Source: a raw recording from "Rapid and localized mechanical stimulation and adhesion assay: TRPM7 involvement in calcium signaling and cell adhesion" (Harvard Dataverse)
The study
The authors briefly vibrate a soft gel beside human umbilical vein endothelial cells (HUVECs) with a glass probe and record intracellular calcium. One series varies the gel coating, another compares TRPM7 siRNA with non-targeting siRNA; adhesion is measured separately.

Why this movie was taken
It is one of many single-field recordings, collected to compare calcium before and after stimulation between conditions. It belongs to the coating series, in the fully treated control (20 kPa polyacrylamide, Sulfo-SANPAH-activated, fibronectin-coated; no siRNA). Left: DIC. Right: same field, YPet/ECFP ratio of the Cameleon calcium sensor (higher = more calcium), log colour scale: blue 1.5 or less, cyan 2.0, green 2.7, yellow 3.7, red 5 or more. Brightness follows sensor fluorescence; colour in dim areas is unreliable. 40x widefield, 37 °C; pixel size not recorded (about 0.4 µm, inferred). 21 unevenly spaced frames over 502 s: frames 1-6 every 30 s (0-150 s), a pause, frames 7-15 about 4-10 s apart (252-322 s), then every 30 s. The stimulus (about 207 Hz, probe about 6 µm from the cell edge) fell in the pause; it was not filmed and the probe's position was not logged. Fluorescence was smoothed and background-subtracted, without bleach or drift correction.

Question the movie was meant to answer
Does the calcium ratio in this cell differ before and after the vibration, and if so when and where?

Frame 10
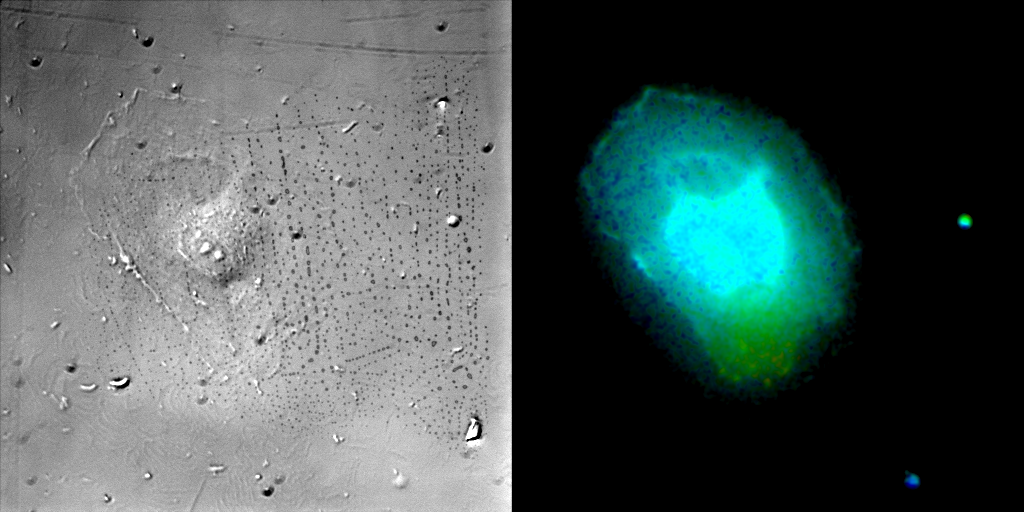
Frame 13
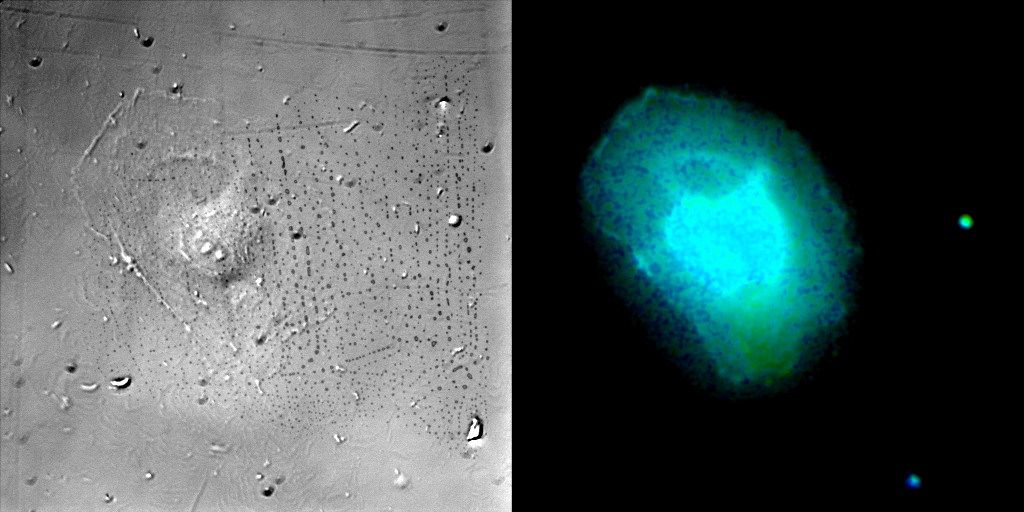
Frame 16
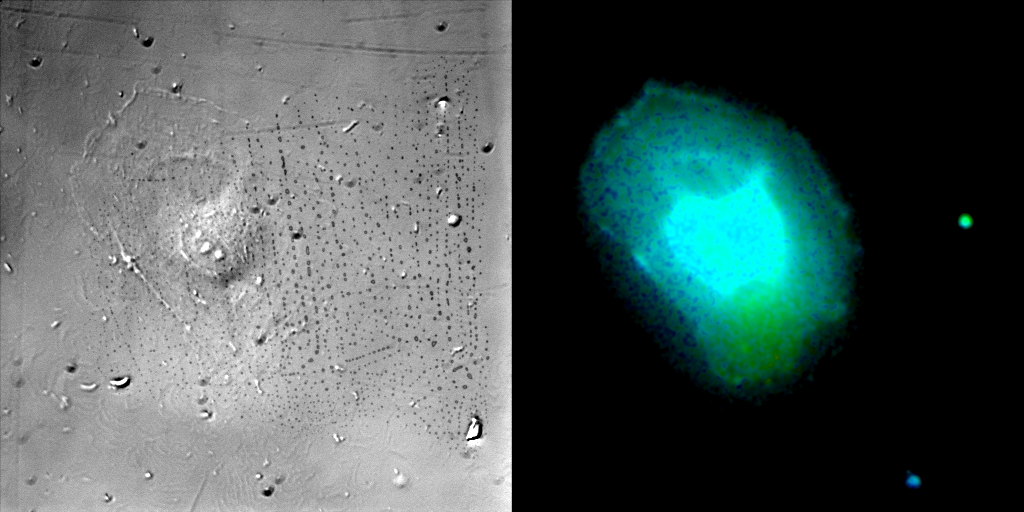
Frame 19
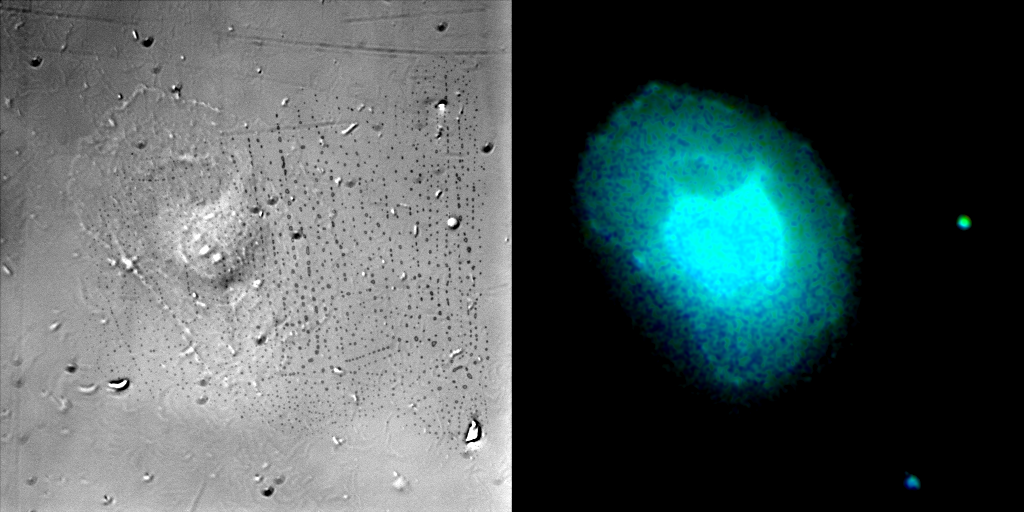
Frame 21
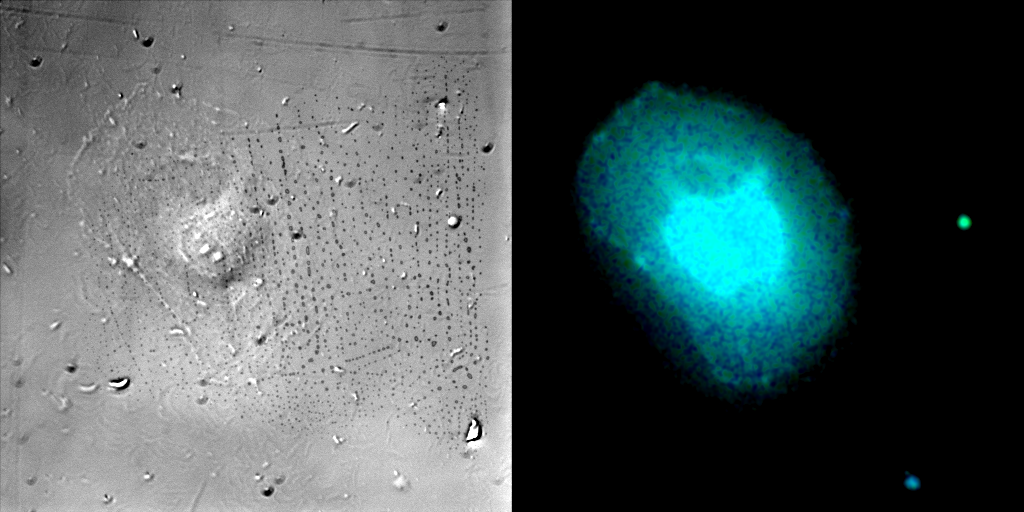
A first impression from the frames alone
The pole that surged fires a second, weaker calcium rise with no recorded second stimulus. Seen: after the first surge falls to a plateau near 2.2, the same pole climbs to about 2.4 in one 30 s gap (frame 15 to 16). The patch roughly doubles in area, then returns to about 1.9 by frame 19. The far lamella stays near 2. Inference: the pole may be an excitable site primed by the first event (IP3-receptor cluster, partly refilled ER, reopening channels) and not just a passive place where probe-driven calcium lingers. The two events are about 100 s apart, which could be one cycle of a slow local oscillation, but two events cannot establish a period. A sister cell that fired twice at one end before stimulation makes spontaneous local firing a real alternative.

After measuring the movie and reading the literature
A shaken cell edge fires calcium again
In one blood-vessel cell, about 90 seconds after one end showed a large calcium rise following a brief vibration, that same end showed a second, much weaker rise with no second stimulus logged; whether the vibration caused it is untested, and a sister cell fired repeatedly at one end before any logged stimulus.

The tests that would settle cause and mechanism cannot be run on these files: raw channels, blockers, and long recordings with and without vibration. What can be said concerns one event in one cell.

That event is real. In a zone fixed by the first surge, the ratio falls from 4.3 to a flat 2.14 at 293-322 s, steps to 2.33 at 352 s, and is at its baseline of 1.95 by 442 s. The step forms one patch of 33 blocks where other non-surge frame pairs give five or fewer. It exceeds every one of 60 comparison discs elsewhere in the cell (0.064 against at most 0.044). The rest of the cell moves about 1%. Channels rebuilt from the display change in opposite directions, as in the undoubted surge (+4.5% and -4.3%, against +38% and -35%). Median, mean and weighted ratio agree, so averaging did not make it. DIC position and sharpness are steady.

A passive remnant should only fade, so a step up from a plateau implies new entry or release at the pole. That is inference, and it supports the first reader's 'active site' over 'lingering calcium'. IP3 receptors, refilled stores and reopening channels remain untested, and a lesion or channel leak that briefly worsens is not excluded. Two events give no period.

In the five other movies the pattern is uncommon. One cell (C3) shows small re-rises at its surged zone, +2.9% and +2.6%, while the rest does not rise. C2 fires twice at one corner before its logged stimulus and again at its last frame. The low-fibronectin cell's later rises are mostly cell-wide, a fully coated cell from another day shows none up to 406 s, and the uncoated cell has no surge. Repeated local firing thus does not need the vibration in at least one cell, and priming is not shown.

A rod-shaped particle moves towards this pole. At 352 s it is still 18 px outside the cell and 89 px from the calcium centre, and it lies over the cell later when calcium is at baseline. Contact is an unlikely trigger, though 30-s gaps cannot exclude it.

The source paper scores only the maximum after stimulation; the passages read mention no second rise. The nearest opened paper, PMC3203865, describes local and global responses in the same assay, and repeated local pulses at cell edges are known. What is left as new is a single weak second rise at a stimulated pole: a modest new case of a known behaviour.

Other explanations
1) Continuing influx through channels or a small lesion at the stretched tip, briefly worsening. For: plateau about 10% above baseline, highest near the tip, ended by 442 s. Against: flat for four frames, then a step over the whole zone. About 25%. It cannot be separated from the favoured account without blockers.
2) Spontaneous firing independent of the vibration. For: C2. Against: six quiet baseline frames here. It is one form of the favoured account, roughly half of that 55%.
3) Contact by a rod-shaped particle drifting or moving to the pole in DIC. Against: at frame 16 it is 18 px outside the dim cell edge and 89 px from the calcium centroid; it is at the edge by frame 17 as calcium falls and over the cell at baseline later. For: its arrival is close in time, and contact between frames cannot be excluded. About 10%.
4) Unlogged second stimulus or disturbance. No probe in the sampled DIC frames and no pause in the times. About 5%.
5) Display, focus, background or averaging artefact. Against: opposite reconstructed channels, null discs, stable far field. About 5%, since raw channels were not seen.

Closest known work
Nearest opened: PMC3203865, same group, HUVEC and Cameleon with lateral vibration; local or global responses, influx first then PLC/IP3/ER release. Same: local surge near the probe. Left as new here: one weak second rise in the surged zone of one cell, not mentioned in the passages read.
PMC4421034 (opened at passages): review of repeated local calcium pulses at the front of migrating cells, IP3 receptors with stretch-activated TRP channels. Same: repeated local edge events. Differs: no vibration.
PMC4337650 (opened at passages): laser-tweezer force evokes oscillations in mesenchymal stem cells in calcium-free medium, but not in bovine aortic endothelial cells, which speaks against a general force-evoked store oscillation in endothelium.
PMC10706333 (opened at passages): endothelial review; an initial rise may be followed by repetitive release or a plateau; pulsars recur at fixed sites, in native vessels.
PMC4203723 (abstract opening only): stretch-initiated oscillations in human mesenchymal stem cells.

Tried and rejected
Noise: rejected by fixed ROI, blocks and null discs. Averaging: rejected, median and mean agree. Same-direction channel change: rejected on reconstruction only. Drift or focus: rejected. Cell-wide change at frame 16: present but only about 1%. Rod contact: disfavoured.
Against my reading: C3 steps are small; FN-D1-C1 rises are mostly cell-wide; 04-23 NORMAL-D1-C1 shows no second rise; C2 fires before its logged stimulus and its late rise is partly cell-wide; some null discs reach 0.044 against the pole's 0.064.
Not claimed: edge contraction (tip edge moves about 4 px but brightness changes with ratio); the DIC line on the pole's left edge at frames 17-18, which coincides with the rod. Difference-defined ROIs in a check are circular and not relied on.

